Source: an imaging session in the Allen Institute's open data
# A mouse that looks elsewhere when it runs: gaze and gain in layer 2/3 of visual cortex

This mouse spent its hour stopping and starting. It ran 150 separate bouts, and as it set off its eye usually jumped sideways, often to jump back when it halted. Its visual cortex therefore met two changes at once. Running amplified the cells' responses, by up to about twofold. It also handed them a different piece of the screen.

The bouts were frequent enough, and the link loose enough, to tell the two effects apart. The amplification behaved like a switch: it ignored speed and largely ended within about a second of the last step. The eye movements changed which cells fired. A gaze shift of ten degrees altered the response to a film far more than the passing of half an hour did.

## The circuit and the experiment

Excitatory neurons in layer 2/3 of primary visual cortex combine input from layer 4 and the thalamus with input from their neighbours, and send the result to higher visual areas. Each responds to a small region of the visual field, its receptive field, and neighbouring regions are laid out as a map across the cortex. Local inhibitory cells restrain them, and signals related to movement and arousal adjust their gain, the size of the response to a given input.

The recording, from the Allen Institute's V1 Deep Dive project, followed these cells in a 104-day-old male mouse whose excitatory neurons carried the calcium indicator GCaMP6s. Six planes, 146 to 226 micrometres deep, were each imaged six times a second. Many cells appeared in more than one plane, and 2,086 outlines came down to about 1,400 distinct cells. "Activity" below means firing inferred from their calcium signals. It includes some background, so its ratios tend to understate changes.

The mouse was head-fixed, free to run, and had no task. In separate blocks it saw drifting gratings that filled either the screen or a small patch, flashed bright and dark squares, rapid series of photographs, a 30-second film shown 30 times, and five minutes of plain grey.

The squares revealed a receptive field in 39% of cells. Some 23% were tuned to full-screen gratings and 26% to the patch, 47% distinguished among photographs, and 78% followed the film. The receptive fields also served as a ruler for the eye, so eye angles here are approximate: they assume that fields follow the eye fully and that the squares were 9.3 degrees wide.

## 1. Starting and stopping throw the eye in opposite directions

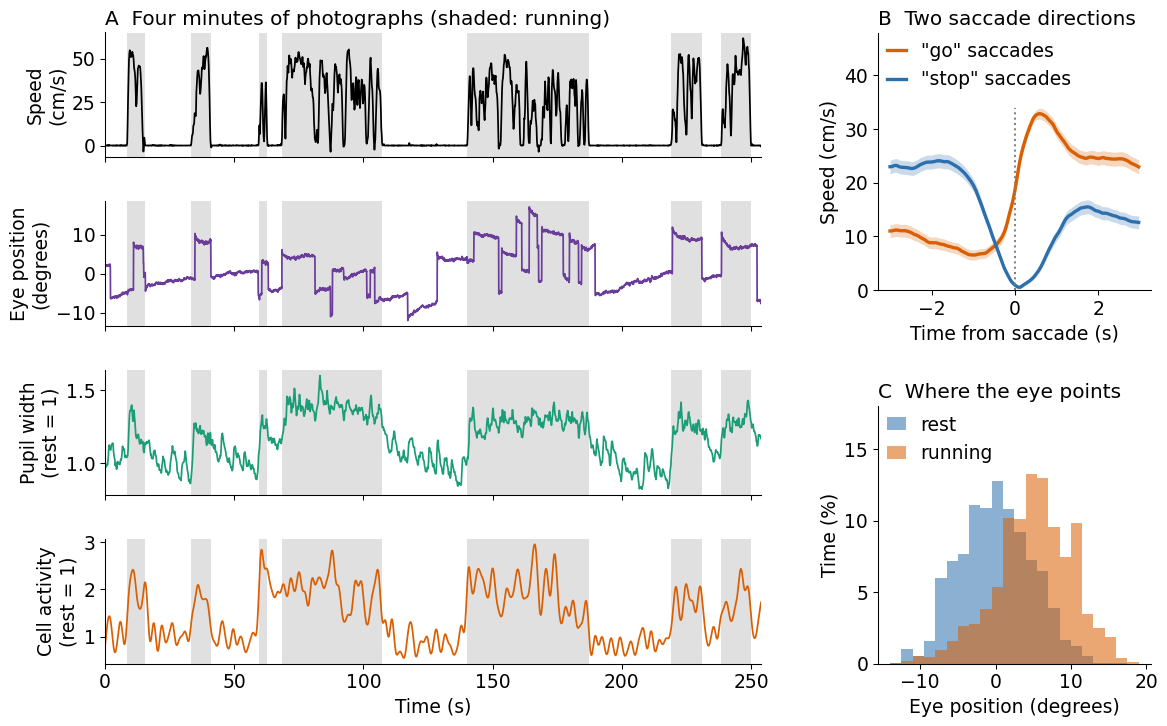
The mouse ran about 40% of the time, typically at 33 cm/s, in bouts with a median length of 7 seconds. It made 432 saccades, or rapid eye movements, almost purely horizontal and with a median size of 8 degrees. They came 11.5 times a minute during or near movement and only 1.4 times a minute in settled rest.

Their direction revealed what the legs were doing (panel B). Of 199 saccades one way, 86% coincided with acceleration, and half a second after 97% of them the mouse was running. Of 233 saccades the other way, 87% occurred with the mouse at a standstill, often one it had only just reached. I will call them "go" and "stop" saccades. Two thirds of bouts began with a go saccade, against 16% expected by chance, and half ended with a stop saccade. The legs led, by about 0.2 seconds in both cases.

As a result the eye pointed about 5 degrees further in the go direction during running than at rest (panel C). The offset had the same sign in all eleven blocks of the session, including the grey screen, so no particular stimulus caused it.

The cortex registered these jumps. After 38 saccades made during stimulation but without any running, activity briefly rose 1.7-fold. It rose 1.6-fold after saccades on the grey screen, although many of those accompanied starts and stops, and brain movement may contribute.

Other work shows that saccades in head-fixed mice accompany attempted head turns and can be driven by the superior colliculus (Zahler and colleagues, 2021). Saccades also send visual cortex a non-visual signal through the pulvinar nucleus of the thalamus (Miura and Scanziani, 2022), which could contribute to the burst on grey. My guess is that this mouse habitually twisted to one side as it pushed off, and its eye went along. The direction may well be a personal quirk.

## 2. Receptive fields travel with the eye

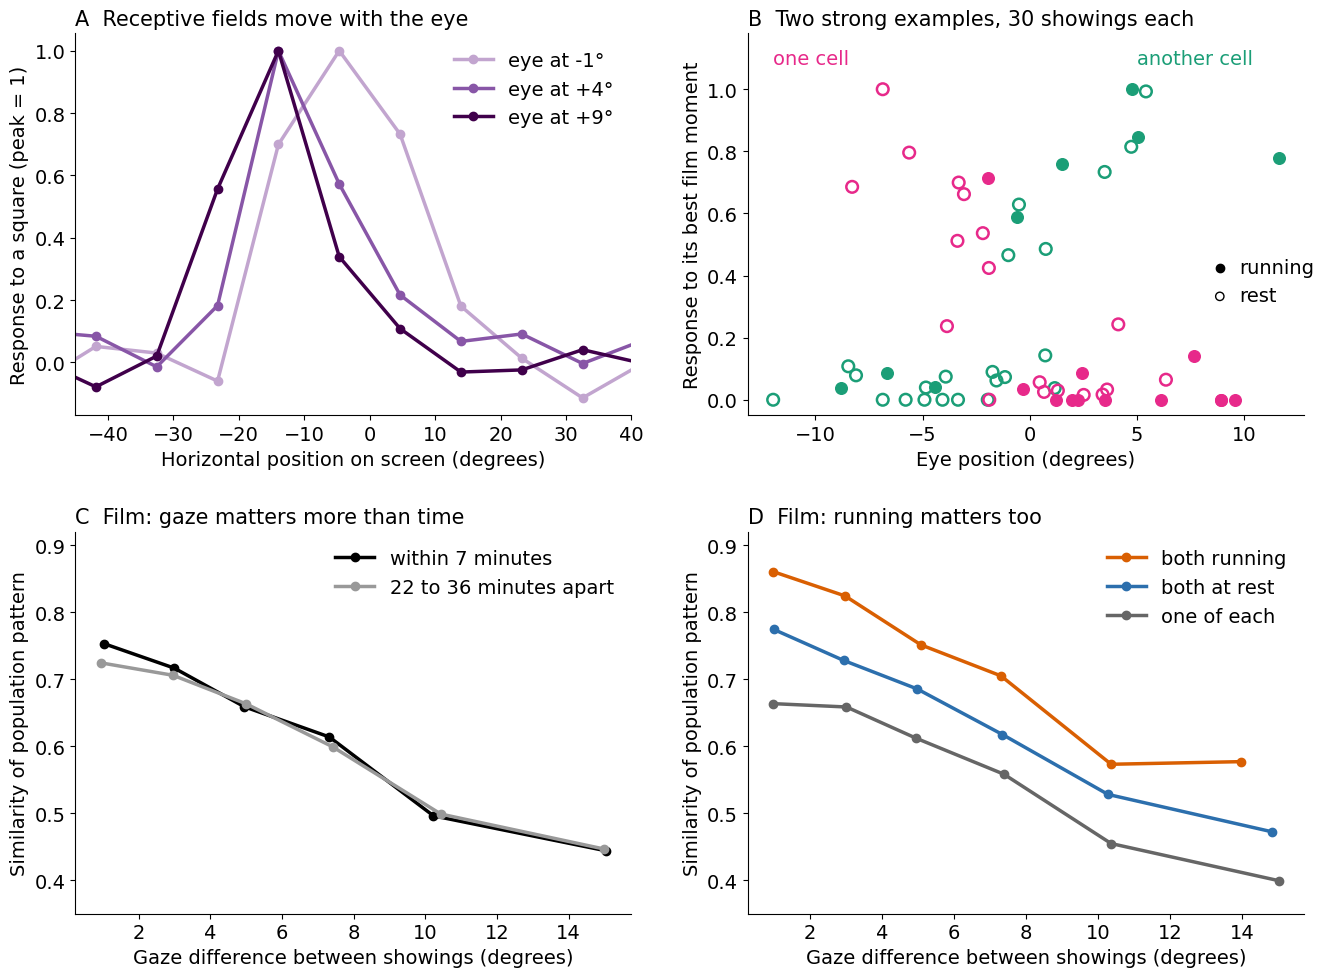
When the eye moved, the cells' receptive fields moved across the screen (panel A). Among 290 cells that could be mapped at both ends of the eye's usual range, 98% shifted the same way, by a median of 11 degrees, roughly one square. Allowing for gaze improved the prediction of held-out responses in 91% of the 557 mapped cells, raising the mean correlation from 0.19 to 0.24. Eye positions taken from the wrong times gave no benefit.

The shift was not a disguised effect of running. A given eye movement displaced the fields by nearly the same amount within running periods and within rest periods.

These distances are large for this piece of cortex, whose whole map spanned about 24 degrees horizontally. One ordinary saccade moved the image across a third of it. The grating patch showed the consequence directly. With the eye at one end of its range, cells on one side of the map were 0.52 times as active as those on the other side. With the eye at the other end, the ratio was 0.69. Full-screen gratings, which cover the map wherever the eye points, gave no such change (0.88 and 0.85).

The mechanism is the expected one: the cells are wired to places on the retina. What this session adds is that a stimulus fixed on the screen can sit systematically on different neurons during running and rest.

## 3. Gaze changes the response to a film far more than time does

Some cells that looked unreliable were responding faithfully to a changing input. The two in panel B, picked as strong examples, each answered one moment of the film when the eye was on one side and stayed almost silent when it was on the other. Their preferred sides were opposite.

The population behaved in the same way. Similarity here is the correlation between the patterns of activity, across the 1,106 film-following cells, on two showings of the same two seconds. It averaged 0.74 when gaze matched within 2 degrees and 0.50 when gaze differed by 9 to 12 degrees. It fell with gaze difference in all fifteen segments of the film. These high values owe much to about 30 strong responders, which carried half the variance. With all cells weighted equally, similarity fell from only 0.18 to 0.11.

Time did little by comparison (panel C). Showings about half an hour apart with matched gaze had a similarity of 0.72. Showings less than three minutes apart, but with gaze differing by over 9 degrees, reached only 0.49. A small effect of time remained, since back-to-back showings with matched gaze reached 0.80.

Gaze was not everything (panel D). With gaze matched, two running showings had a similarity of 0.86, two resting showings 0.77, and one of each only 0.66. If running simply multiplied every cell's response by the same factor, the mixed pairs should have fallen between the other two. Running therefore also changes the balance among cells.

With the strongest responders dominating, gaze explained 27% of the variation in similarity, and running and pupil size together 10%. With all cells weighted equally the order reversed, to 16% and 22%. Elapsed time added less than 1% either way.

The likely reason for the gaze effect is that these cells fire only when a suitable feature lands on a small receptive field, so a modest displacement takes one cell below threshold and another above it. Sadeh and Clopath (2022) argued from other Allen recordings that behavioural change can be mistaken for drift in the neural code. This session supports that over half an hour. It says nothing about drift over days.

## 4. Running amplifies vision by an amount that depends on the stimulus

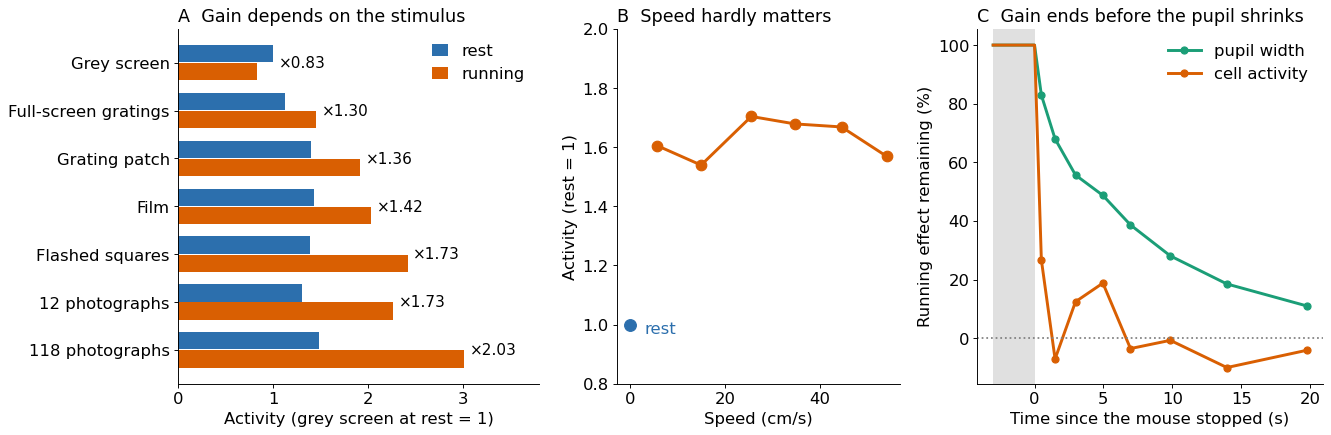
Running had no single gain (panel A). It multiplied population activity by 2.03 during the series of 118 photographs (95% interval 1.82 to 2.25), by 1.73 during both the flashed squares and a short loop of 12 photographs, and by 1.42 during the film. The grating blocks gave only 1.30 to 1.36, but that includes their grey gaps. While a grating was showing, the gain was 1.4 for the patch and 1.8 for the full screen, as high as for the squares. On plain grey it was 0.83 (0.72 to 0.97), a slight suppression.

The same cells could change sign. On grey, running suppressed 17% of cells and excited no more than chance would give. During the long photograph series it excited 42% and suppressed under 1%. Of the 238 cells suppressed on grey, 42% were excited during photographs and only one was still suppressed.

The amplification was not produced by the eye. It survived matching gaze between running and rest, and leaving out the moments around saccades. Nor was it glow from surrounding tissue: large calcium transients belonging to the cells themselves became 2.2 times as frequent during photographs and about a third less frequent on grey. The suppression on grey is less secure. It rests on one five-minute block and vanished when gaze was matched. The safe conclusion is that sustained running added nothing without a visual pattern.

Running also made the responses more informative. From a single response, a photograph could be picked out of twenty candidates 84% of the time during running and 55% at rest. The photographs came in two fixed orders, which helped: across orders the figures were 74% and 50%. Gaze mattered too. During running, accuracy was 93% when gaze matched the reference showing within 3 degrees and 68% when it differed by more than 9.

Running is known to affect excitatory cells much more during visual stimulation than in darkness (Pakan and colleagues, 2016). One proposed route is that it activates VIP interneurons, which inhibit somatostatin interneurons and so release excitatory cells, although that scheme alone fails when stimuli are present (Dipoppa and colleagues, 2018). No inhibitory cells were recorded here. My guess is that running favours responses to abrupt onsets, which the photographs and squares supplied three times a second. Each stimulus had its own blocks, however, so time in the session may contribute.

## 5. The gain is a switch that follows movement more closely than the pupil

Across the film, squares and photographs, activity doubled in the first second of a bout and then settled near 1.6 times the resting level. It was still there more than 16 seconds into long bouts. Speed hardly mattered: from about 5 to 55 cm/s the gain stayed between 1.54 and 1.70 (panel B).

The pupil, the usual index of arousal, was 23% wider during running. But pupil and cortex parted company when the mouse stopped (panel C). Only 27% of the extra activity remained in the first second and none was detectable in the next, though up to a fifth returned briefly later. With the gain gone, the pupil still held 68% of its dilation, and it took about five seconds to lose half.

The iris is slow, so some lag is expected. Yet pupil size was also a poor guide more generally. At the same moderately wide pupil, activity was 1.55 times the resting average if the mouse was running and 1.04 if it was still. Across most of the resting pupil's range, activity stayed within 10% of its average. Only the widest resting pupils came with a clear rise, of 15% or more.

Pupil dilation tracks both noradrenaline and acetylcholine inputs to cortex (reviewed by Larsen and Waters, 2018). The gain in these cells seems to need something faster than the slow fading of arousal. A brisk cholinergic signal or an input from motor circuits would fit, but the recording cannot choose between them.

## 6. At rest, a full-screen grating redistributes activity and adds little

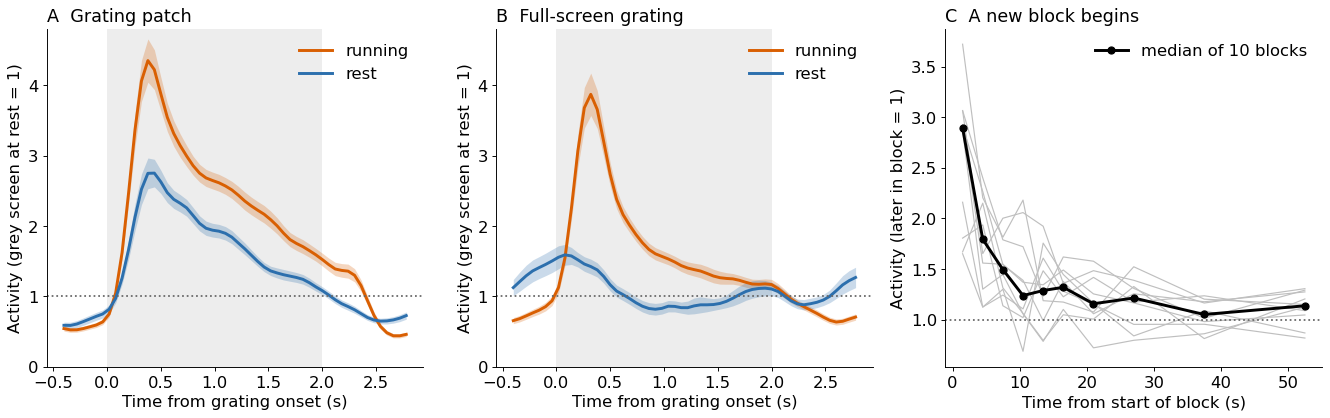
A high-contrast grating covering the whole screen might seem a powerful stimulus. In the resting mouse, total activity during it was only 1.05 times the grey-screen level (panel B), whereas the small patch raised it to 1.79 times (panel A). Background partly masks a real response: the cells' own large transients doubled for half a second before returning to the grey level. On that measure the full screen averaged 1.3 and the patch 2.8.

The nearly flat total concealed an exchange. The 169 cells identified as tuned from running trials alone were 3.5 times as active at rest as they were on grey. All the other cells together fell to 0.76. The population still signalled which of twelve directions was shown on 68% of resting trials, where chance is 8%.

Running brought a strong response, but mostly a brief one. Full-screen activity reached 3.1 times the resting grey level in the first half second and sank to 1.3 in the grating's last second, perhaps as adaptation or inhibition built up. The patch response began at 3.4 and held at 2.1. Only about 2% of cells responded distinctly to a grating's disappearance. At rest, however, the gaps between full-screen gratings held irregular bursts, averaging 1.4 times the grey level, that barely showed in large transients.

The patch's advantage is the mark of surround suppression, the weakening of a response by stimulation outside the receptive field, and it was far from uniform. Of 523 tuned cells, 39% responded at least twice as strongly to the patch, but about a quarter responded at least twice as strongly to the full screen. Cells with fields far from the patch's centre leaned slightly towards the full screen, so some were probably just missed by the patch. Cells tuned to both kept their preferred orientation, to a median of 5 degrees.

Somatostatin interneurons are known to contribute to surround suppression (Adesnik and colleagues, 2012), and running is known to weaken it (Ayaz and colleagues, 2013). Here it clearly did so only early in the session, when full-screen activity was 58% of patch activity at rest and 81% during running. In the late blocks the figures were 61% and 64%.

## 7. A new block brings a surge that fades in ten seconds

Some of the largest responses of the hour came when a block of stimuli began (panel C). Activity was a median five times its later level, in the same running state, in the first second, and 2.9 times over the first three. It fell to 1.8 in the next three seconds and to about 1.2 by ten seconds. Even so the surge was sparse, with large transients in about 5% of cells against the usual 1 to 2%.

The surge did not require a startle. Four blocks began with the mouse still. In two the pupil widened by a quarter, but the other two gave a full surge with neither running nor dilation.

Recovery from adaptation probably explains part. When a skipped trial lengthened the grey gap from one second to four, the first half second of the next patch response was 1.5 to 2 times the usual size, though there were only seven such trials. Full-screen responses recovered less reliably. Synapses that depress with use and recover within seconds are a plausible basis. The first six blocks opened at 2.9 to 3.7 times their later level and the last four at 1.7 to 2.2, which could reflect familiarity, elapsed time or the fact that three of the four began at rest.

Once the surge had passed, responses held up well over the hour. Film responses in the second block were 1.05 times those in the first, allowing for running, and resting grating responses changed by about 5% or less. The clear exception was the full-screen response during running, which was 23% smaller 45 minutes later.

## What the session suggests

In this one mouse, the output of layer 2/3 depended on where the eye pointed, on whether the legs were moving, and on what had been seen in the last few seconds. With gaze and running held equal, the strongest cells answered a film very repeatably. Part of what would pass for noise or drift followed the animal's visible behaviour.

All of these links are correlations, and other mice may not tie eye to legs so tightly. Where they do, a cell that seems to prefer running may partly prefer what the running mouse is looking at.

